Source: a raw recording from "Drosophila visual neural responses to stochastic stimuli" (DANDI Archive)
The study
The authors alter ion channel expression in single cell types of the fly motion-detection circuit and ask how the timing of excitatory and inhibitory inputs sets the speed tuning of the direction-selective T4 (light edges) and T5 (dark edges) cells.

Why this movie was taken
It is one of many recordings comparing manipulated flies with controls. By its label (T4T5_GC6f_CT1) this female is a genetic control: CT1 driver, no manipulation. The optic lobe of the living fly is imaged by two-photon microscopy (930 nm); T4 and T5 carry GCaMP6f, brighter when calcium rises. Left: fluorescence. Right: dF/F against each pixel's 25th percentile in this clip, -67.4% (black) to +545.3% (white). The clip covers 0-59.69 s in 195 frames, about 0.31 s apart, each averaging 4 raw frames (1-780 of 12762; 13 Hz assumed), so faster changes are blurred. Visual stimuli were used in the session, but what was shown during this clip is not stored. The scale is not recorded. Frames appear already motion-corrected; black margins and jumps can remain, and 12 shifted raw frames were moved back. Uniform flicker or horizontal stripes are probably stray stimulus light. Orientation may be rotated or mirrored; no structure is labelled. The clip was not chosen for its content and may be uneventful.

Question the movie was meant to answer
Does calcium in T4 and T5 neurons of a control fly change during the session, and if so where and when?

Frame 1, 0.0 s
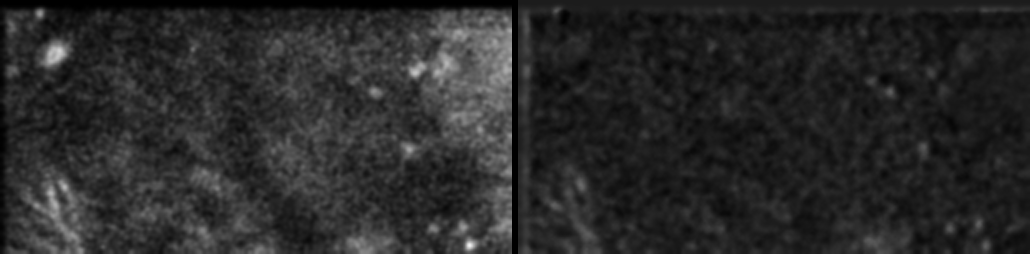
T4 and T5 are the fly's first direction-selective neurons: T4 dendrites in the medulla detect moving light edges, T5 dendrites in the lobula moving dark edges. From other work, each cell compares excitatory and inhibitory inputs from neighbouring points in visual space, so depolarization, and with it calcium entry, is strongest for one direction. Their axons sort by preferred direction into four lobula plate layers. CT1, one giant amacrine cell per optic lobe, supplies GABAergic inhibition to both dendrite types. Here CT1 carries the driver but no channel manipulation, so this fly shows how the circuit behaves with its normal input timing, the reference for the altered flies.

At the start, T4 and T5 are mostly quiet. GCaMP6f gives a dim, diffuse signal across what is probably neuropil, where fine processes blend together, and dF/F sits near baseline almost everywhere. A fan of fibre-like processes, probably neurites, and a few small puncta, perhaps terminals or neurite cross-sections, lie slightly above baseline, hinting at modest local calcium. The brightest compact body has almost no dF/F, so its brightness probably reflects dense or persistently bright indicator rather than a current response. One frame cannot separate weak activity from noise, nor reveal whether a stimulus is on.

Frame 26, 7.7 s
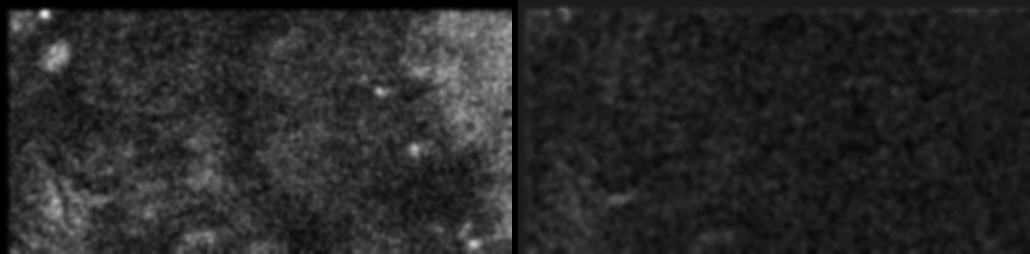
T4 and T5 stay mostly quiet over these eight seconds: dF/F lies near baseline across the neuropil, with no travelling or field-wide calcium rise. A uniform background, equally strong over bright and dim tissue and so probably stray screen light, falls slightly in the first four seconds and then holds low. That fits a dark screen without motion, and little drive to these cells.

Two local changes stand out. A small spot beside the fan of neurites brightens at 4.0 s, peaks at 4.6 s and mostly fades by about 5.2 s, probably brief calcium in one neurite or terminal. The fan itself fades within about 2.5 s, stays faint, then returns at 7.7 s along much the same outline, with a short side process beside it.

The compact body and puncta keep their places and sharpness while the fan comes and goes, so calcium in the neurites now explains it at least as well as a change of focus. Depth movement may still alter single branches.

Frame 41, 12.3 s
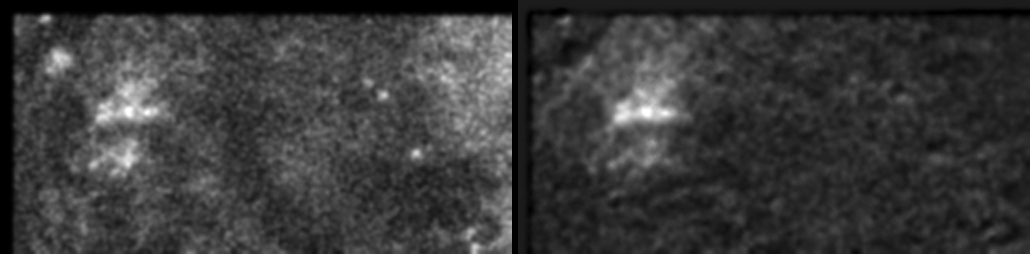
T4 and T5 are now probably responding to visual motion. A field-wide background rises from about 7.5 s by the same amount over bright and dim tissue, as it does in other control flies, so it is probably stray light from a brightening screen, not calcium. At the same time the fan of neurites stays lit until about 9.2 s and a diffuse patch glows briefly at 8.3 s, perhaps a response to the first light.

Stronger calcium follows. A patch in mid neuropil brightens at 10.8 s and holds its place until 11.4 s. Other processes light up at the upper edge of the imaged field at 11.7 s, and by 12.3 s activity lies deeper, in a bright band with a weaker cluster beside it. The step inward from that edge fits a bright edge crossing the retinotopic map; the earlier patch does not travel and is probably a separate group.

Gradual brightening favours T4, which in other work responds to light increments (PMC5582866). The compact body and puncta shift only slightly, so focus alone cannot explain these rises. The band and cluster may be separate arbors; anatomy is unlabelled.

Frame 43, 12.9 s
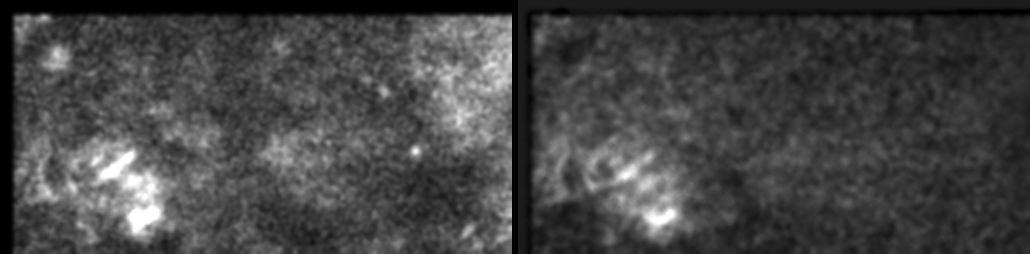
T4 and T5 activity is now moving stepwise through neighbouring processes, as one travelling sequence. The band active at 12.3 s has halved by 12.6 s and is down to about a fifth by 12.9 s, while the region of the weaker cluster beside it brightens sharply into oblique strands and bead-like spots. By 12.9 s those dim in dF/F and the peak lies farther along the same direction, away from the upper edge of the imaged field.

In a retinotopic map, this order fits an edge sweeping across visual space and recruiting one set of cells after another, each falling as its inhibition arrives or the edge leaves. The background light is still rising, so the edge is probably bright and the cells mainly T4, though the stimulus itself is not recorded.

Halving in about 0.3 s is what GCaMP6f can follow: its half-decay in rat hippocampal dendrites is near that value (PMC5138832), so no depth movement is needed. The compact body and brightest punctum stay put. A faint central patch also rises, perhaps a second arbor region responding weakly.

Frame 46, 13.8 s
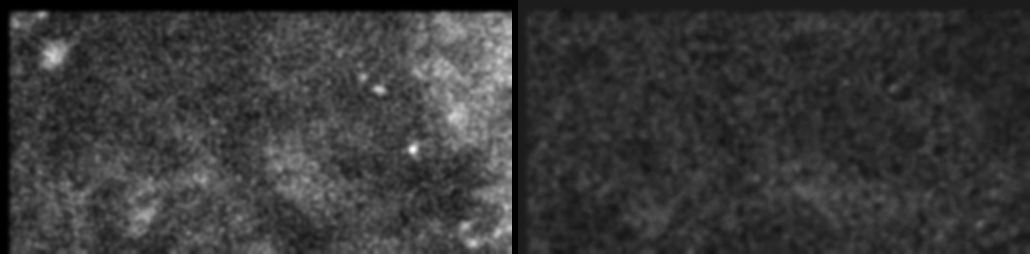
The T4 and T5 sequence is ending, with calcium falling in roughly the order it rose. By 13.2 s the oblique strands have mostly faded, while the spot farthest along the path stays active. That spot weakens by 13.5 s and is close to baseline by 13.8 s.

At 13.2 s a small group of processes at the lower edge of the central neuropil also brightens briefly, farther along the same direction than the faint central patch seen before. This supports the idea of a second arbor region crossed by the same travelling activity, perhaps another layer of the map, though its response is weaker. An edge leaving this part of the visual field would explain the shutdown: excitation ends, calcium is cleared, and inhibition, including CT1's, may help but is not measured here.

Loss within about a second fits GCaMP6f decay. A second punctum reappearing beside its neighbour at 13.8 s suggests slight depth movement, which may hasten the apparent fall.

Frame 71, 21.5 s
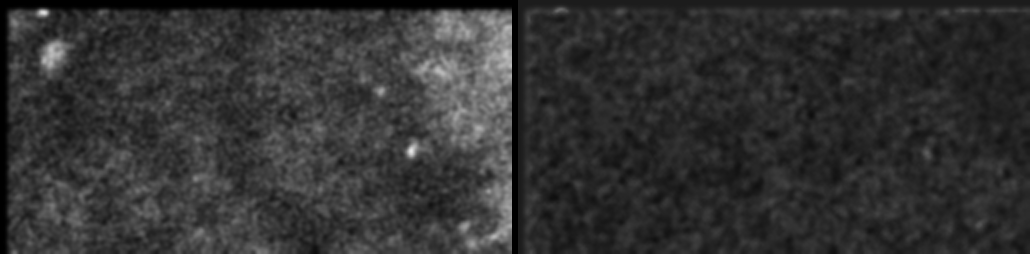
T4 and T5 have returned to rest and stay there for about six seconds. At 13.8 s a weak glow remained in the central neuropil and in a smaller patch toward the lower edge. By 15.1 s most of it is gone, and by 16.3 s both regions match the surrounding dF/F. The sequence therefore had a faint tail past 13.8 s, probably GCaMP6f and calcium clearing after excitation ended.

No patch then brightens again through 21.5 s, although the uniform background stays high until about 20 s and only then begins to fall. If that background is stray screen light, as seems likely, the screen is bright but steady, with no edge crossing it. T4 and T5 signal motion, so a constant bright field should leave them quiet, and their silence here fits a stimulus that has finished its sweep.

The bright spot at the upper edge of the field from 15.1 s accompanies a dF/F line along the frame margin, so it probably reflects a small shift of the brain, not calcium.

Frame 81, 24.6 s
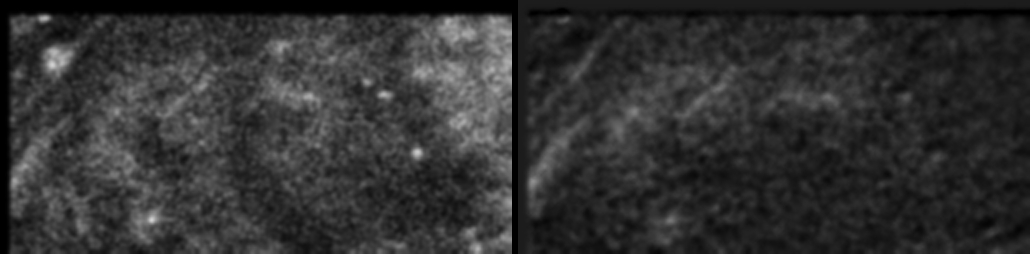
T4 and T5 are responding again, after about ten seconds of rest. They stay quiet through 22.5 s while the background light falls to about half its raised level. A narrow oblique band beside the compact body then brightens by 23.7 s, and at 24.0 s it widens while processes along the upper edge of the field rise slightly. By 24.6 s the first band has faded to a thin remnant, and activity lies deeper in the neuropil: a second parallel band, further strands and a diffuse arc, plus a weak patch toward the lower edge.

This stepwise shift runs the same way as the first burst. It would fit another edge crossing the retinotopic map, with each narrow band a row of processes excited together. Because the light is now dimming, the edge is probably dark and the cells mainly T5, which respond to decrements in other work (PMC5582866).

The compact body and brightest punctum hardly move, and the bands light up in spatial order, which supports calcium as the cause. Much of the neuropil stays near baseline, so recruitment remains regional.

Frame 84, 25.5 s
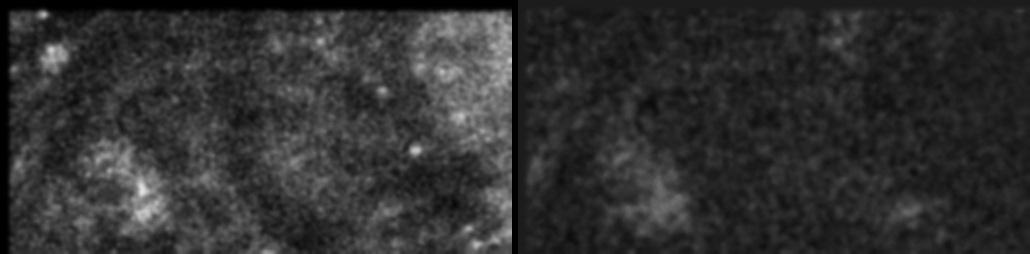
T4 and T5 now give the strongest response so far in this second episode, and it travels. As the oblique bands fade by 24.9 s, a cluster of bead-like processes deeper in the neuropil rises several-fold in dF/F. By 25.2 s its upper part has dimmed and the peak lies nearer the lower edge; by 25.5 s it has fallen to a little under half. The beads are probably terminals or compact arbors of neighbouring columns, recruited in turn.

These beads largely overlap the ones that responded in the first burst, with the same direction of travel. Brightening light then and dimming light now would recruit T4 and T5 respectively, and cells of both types that share a preferred direction end in the same lobula plate layer (PMC5582866), so this could be one layer answering both kinds of edge.

A weaker central patch is clearest at 25.2 s, and another small group appears closer to the lower edge as it fades, again suggesting two map regions crossed in parallel. The compact body and brightest punctum persist, so focus change cannot explain the main response.

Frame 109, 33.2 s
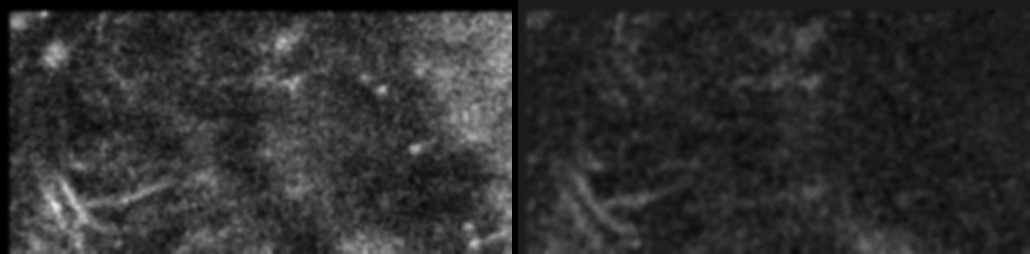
T4 and T5 finish their second response and return to rest. The bead-like cluster near the lower edge is still clearly above baseline at 26.8 s, when a weaker central and upper-edge patch is also visible; by 28.0 s all of it has faded. This tail of over two seconds is longer than indicator decay alone would give, so some drive probably continued while the light was still dimming. The neuropil then stays near baseline, with the background light steady and low, until about 32 s.

From 32.0 s the background light starts to rise again, and the fan of neurites near the lower edge lights up with it. By 33.2 s crossing neurites and a long side process stand out sharply, in much the same outline as when the light first rose near 8 s, and fine branches appear near the upper edge. The compact body and puncta stay equally sharp, so this is more likely calcium in neurites, perhaps driven by the first brightening, than a shift in depth. Faint diffuse rises in central neuropil and at its lower edge also begin.

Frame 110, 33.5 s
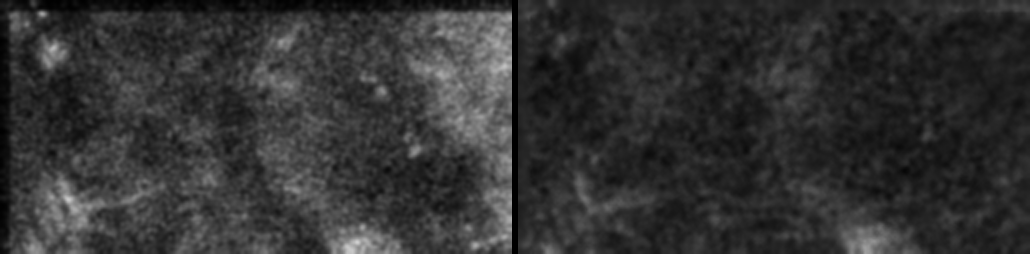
T4 and T5 processes at the lower edge of the central neuropil are probably starting a third response. The faint glow there at 33.2 s becomes a compact patch by 33.5 s, clearly above baseline in both raw fluorescence and dF/F, while most neuropil stays quiet and the background light continues to rise. This strengthens the earlier suspicion that the glow included calcium.

Meanwhile the crossing neurites, compact body and puncta all blur together, so the brain is probably moving while these images are averaged. Some of the neurites' fading may be blur, and the small dF/F rise at one punctum is best explained the same way. Movement could also bring a brighter structure into the patch, but it grew while other landmarks lost sharpness, which favours calcium.

In the two earlier episodes processes near this edge joined late; here they lead. If the rise now spreads inward, that would fit a bright edge crossing the retinotopic map along a different path, perhaps the reverse, but one step cannot show direction and the stimulus itself is not recorded.

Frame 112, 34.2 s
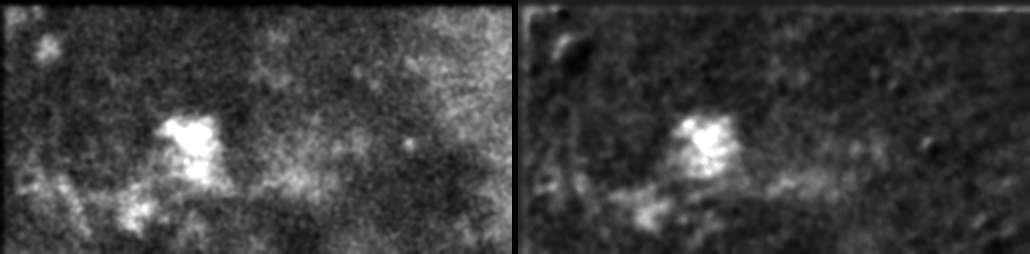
T4 and T5 now give a strong third response that spreads inward from the lower edge, as the last note anticipated. By 33.8 s the leading patch has faded and the peak lies deeper in the central neuropil, while a neighbouring region begins to glow on its side nearest the lower edge. By 34.2 s that region has become a dense cluster of beads, several-fold above baseline and extending toward the upper edge of the field, as the central patch weakens and spreads the same way.

Both regions advance together, opposite to the earlier episodes, which fits motion crossing the retinotopic map in reverse. Most of the new cluster lies beside the strip used before, nearer the central neuropil. Opposite directions drive different T4 and T5 subtypes ending in separate lobula plate layers (PMC5582866), so this is probably a neighbouring layer. The background light is rising, so the edge is probably bright and the cells mainly T4. A second group nearer the lower edge, inside the old strip, also brightens, so the separation is not perfect.

Paired light and dark rims at the compact body and puncta show sideways movement, but far too little to explain the cluster.

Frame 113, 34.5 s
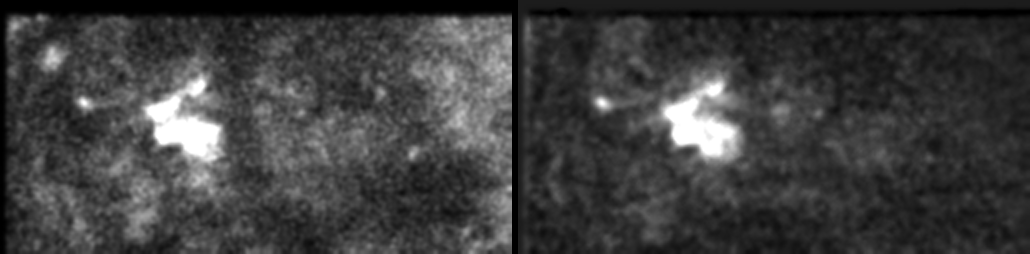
The third T4 and T5 response strengthens and keeps travelling toward the upper tissue edge. The bead cluster has merged into a solid patch at the top of the dF/F scale, with a new arm reaching toward that edge, while its trailing side and the second group near the lower edge have dimmed. The compact body and brightest punctum have shifted slightly the opposite way, so sideways movement cannot create this advance and, if anything, hides part of it. The central patch is fading, leaving weak spots farther along the same path. This supports reversed motion across the retinotopic map, with new columns recruited as earlier ones recover, although the stimulus remains unknown.

An isolated punctum also lights up beyond the cluster, with a faint thin process running toward it. It is probably a neurite of an active cell carrying calcium outside the main arbor, but a depth shift could also have brought it into focus.

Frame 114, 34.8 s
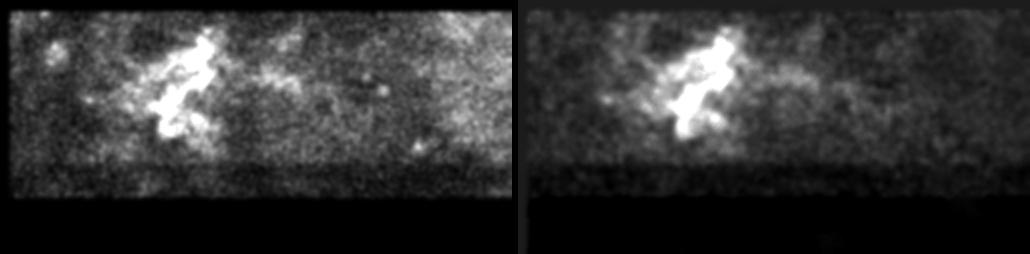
The third T4 and T5 response is still recruiting cells toward the upper tissue edge. GCaMP6f fluorescence now fills a long oblique band whose tip lies well beyond the arm seen at 34.5 s, while most of the trailing side has fallen to a small remnant. The landmark body and puncta shift slightly the same way this time, but far less than the tip advances, so most of the spread is probably calcium. Fainter beads beside the band suggest neighbouring arbors with weaker drive.

The central region keeps pace: a streak brightens with a faint patch beyond it, nearer the upper edge. This supports two map regions crossed together in reverse of the earlier episodes, though the stimulus remains unknown.

The isolated punctum has nearly faded, fitting brief neurite calcium or lost focus. The lower strip's darkness reflects a large motion correction, so activity there cannot be judged, and depth movement may alter the band's outline.

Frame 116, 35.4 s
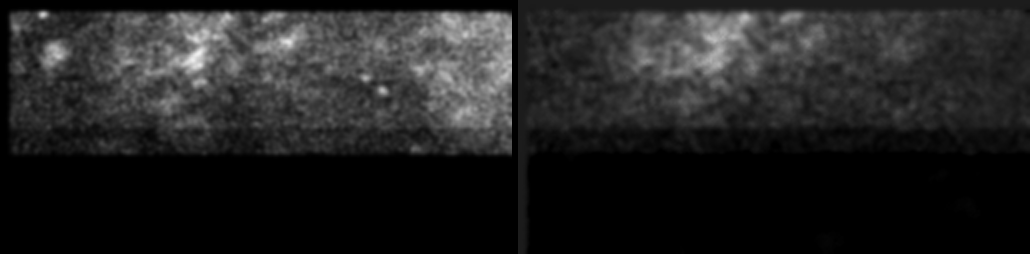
The third T4 and T5 response completes its sweep to the upper edge of the imaged field and then falls away. By 35.1 s the trailing half of the band has dropped to faint strands while its leading end stays at the top of the dF/F scale and touches that edge. By 35.4 s only a diffuse, moderate glow remains. The central region follows: its streak dims at 35.1 s as processes nearer the upper edge brighten, then these weaken too.

Trailing cells recovering first fits an edge leaving their part of visual space before it leaves the leading cells'. From the lower edge to the upper, the active zone crosses the field in about 1.6 s, much like the first burst in the other direction. The activity may continue beyond the imaged tissue.

The compact body and brightest punctum stay in place, so sideways misalignment does not explain the advance. The final drop, to roughly half in 0.3 s, is within reach of GCaMP6f once excitation ends. Motion correction now removes much of the lower tissue, where activity cannot be judged.

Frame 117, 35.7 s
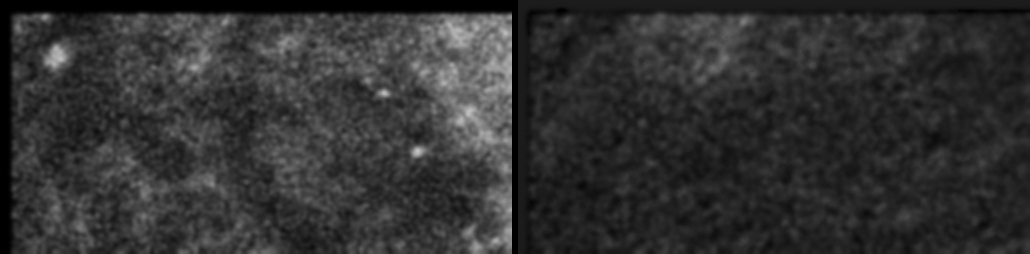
The third T4 and T5 response is almost over. The moderate glow left near the upper tissue edge has dropped to a thin residue in both map regions, just above baseline in dF/F, with a matching loss in raw fluorescence. The sweep thus ends where it was heading, with the last-recruited cells recovering last, which fits an edge leaving their part of visual space and calcium then being cleared; the stimulus remains unknown.

The lower tissue is visible again and lies near baseline, so the cells that led this response have recovered and no new wave is starting there. The bright neuropil beside the puncta also stays near baseline, suggesting that its brightness reflects indicator density rather than current drive.

The compact body and puncta keep their places, so sideways misalignment cannot explain the loss. Their slight changes in relative brightness, after so large a motion correction, leave room for a depth shift that makes the fall look faster.

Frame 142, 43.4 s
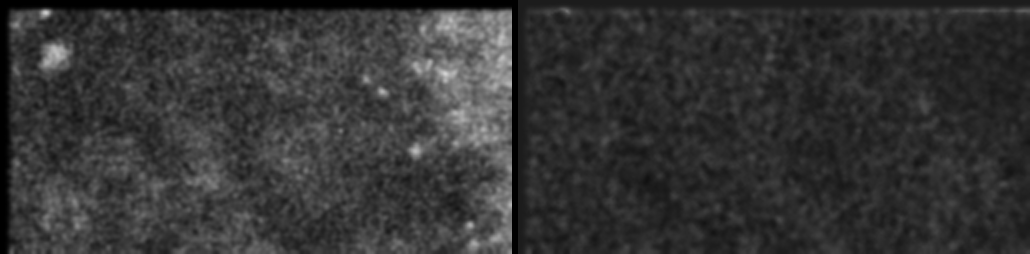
T4 and T5 finish recovering from the third response and then rest for about seven seconds. The residue near the upper edge of the field is gone by 36.9 s, and both map regions stay close to baseline through 43.4 s. The tail was thus about a second or less, as expected for GCaMP6f after excitation ends. Calcium settles back to its resting level, with no lasting elevation and no rebound.

The uniform background climbs to the same raised level as after the first burst and then stays flat, so the screen is probably bright and still. As before, the cells are active while the light changes and quiet while it is steady. This favours discrete drive by moving edges over spontaneous activity. Calcium silence does not mean these cells receive no input: in other work T4 and T5 also receive hyperpolarizing input (PMC6917495), which GCaMP6f reports poorly.

The compact body and puncta hold their places, so loss of the imaged region does not explain the quiet. The thin dF/F line and spot along the upper margin are again residual brain shift.

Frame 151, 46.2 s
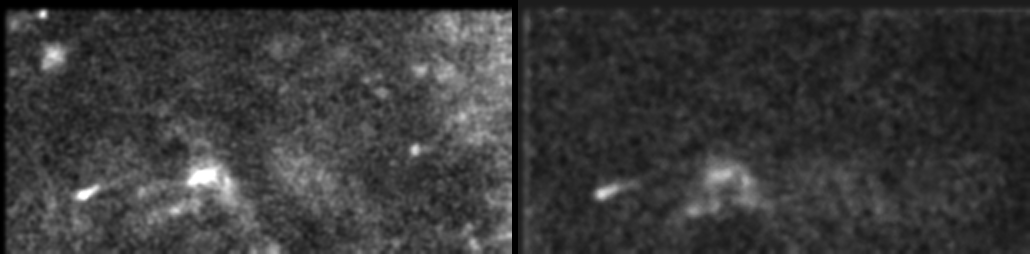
T4 and T5 are starting a fourth response after about ten quiet seconds. The neuropil stays near baseline through 45.5 s. By 46.2 s an arch of processes toward the lower edge, with a weaker strand beside it, has brightened severalfold in raw fluorescence and clearly in dF/F. A faint, broad glow in the central neuropil again suggests a second map region driven in parallel, while the upper half stays quiet. Such a localized, abrupt start fits renewed motion drive to a limited set of columns. The arch sits within the strip used by the third response, but its direction of travel cannot be judged yet. The background light is still high and has not clearly changed.

A separate club-shaped spot with a thin tail pointing toward the arch shows the highest dF/F. It lies where a small spot flared at 4 to 5 s, so it is a fixed process and probably a neurite carrying calcium outside the main arbor. The compact body and brightest punctum stay put, favouring calcium for both; the punctum pair dims slightly, so a little depth movement remains possible.

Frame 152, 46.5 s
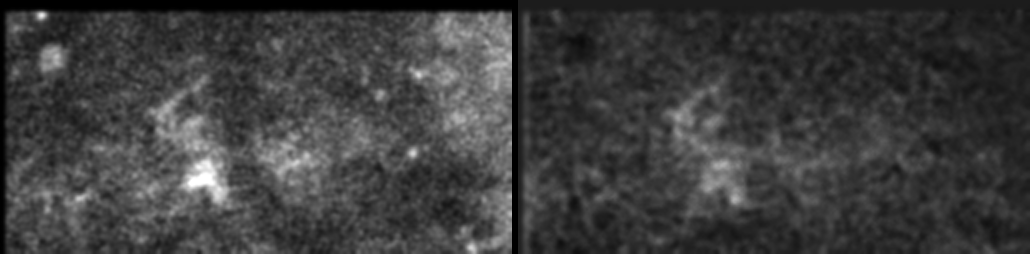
The fourth T4 and T5 response is spreading toward the upper edge of the imaged field, more weakly than the third. The arch still glows, though lower in dF/F, and its side strand has faded. Beyond it, a diffuse patch and a thin oblique strand have risen modestly above baseline. The central region's broad glow becomes a little clearer and extends the same way. This resembles the start of the third response more than the first two, so motion is probably crossing the retinotopic map in that direction again, within the same strip of neuropil. One step is thin evidence, however, and the background light does not yet show what kind of edge drives it.

The club-shaped spot has dropped to about half within 0.3 s but is still visible in place, which fits calcium clearing from a fixed neurite at the pace of GCaMP6f and argues against a brief pass through focus. The compact body looks slightly dimmer and rounder, but it and the puncta keep nearly the same sharpness. The new strand could be a neurite bundle of the newly active cells.

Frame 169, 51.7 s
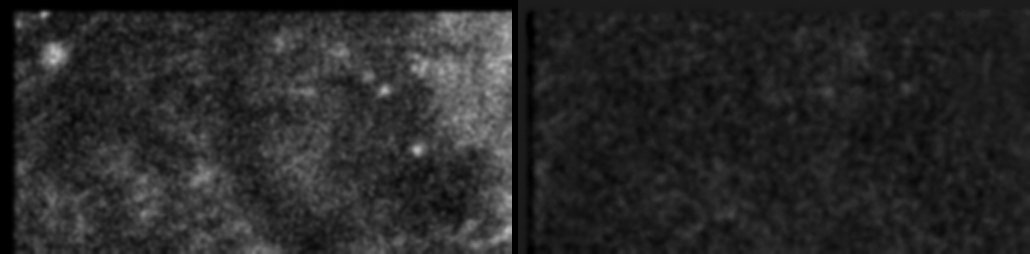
The fourth T4 and T5 response runs on to the upper edge of the imaged field and ends, and the cells then rest for several seconds. By 47.4 s the arch is back near baseline, while modest dF/F lies in a patch at that edge and faintly in the central region's counterpart. This lower-to-upper order matches the third response's direction. All of it is gone by 48.3 s.

An oblique band takes part too. It lights up far from the compact body at 46.8 s and moves closer through 47.7 s, retracing in reverse the path of the bands in the second episode. That orderly return supports calcium in successive rows of processes rather than a bundle drifting through focus.

The background light falls from about 47 s to 52 s, so this response, like the second, probably reflects a dark edge and T5, now moving the other way. The calcium leads the clearest part of that fall, so the match is less tight than for the earlier bursts.

A dim patch stays where the arch was through 51.7 s, which fits weak lingering calcium in processes that remain in view. The slight rises at the puncta are compatible with small movement.

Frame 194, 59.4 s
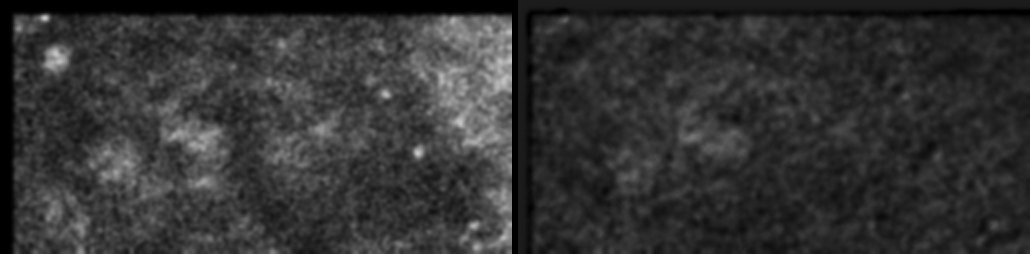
T4 and T5 give a fifth response after resting through 56.0 s, and it begins as the background light starts to rise again. At 56.3 s the fan of neurites near the lower edge brightens abruptly, and it stays lit until about 58.5 s along the outline it showed when the light rose near 8 and 32 s. The compact body and puncta hold their form at the onset, so this is probably calcium in neurites answering the brightening, rather than bundles passing through focus.

A group of bead-like processes, only faint at 56.9 s, has brightened clearly by 57.8 s in raw fluorescence and dF/F. By 59.4 s it is broader and dimmer, and a rounded neighbouring patch, probably another arbor group, has risen beside it. A small patch at the lower edge also peaks at 58.2 s and is gone by 59.4 s. Activity therefore shifts between groups, but without the clean order of earlier sweeps, so its direction is unclear; an edge moving along another axis is one possibility.

The puncta lose some sharpness from 57.8 s, so depth movement may affect the later patches. Rising light makes T4 the likelier source.

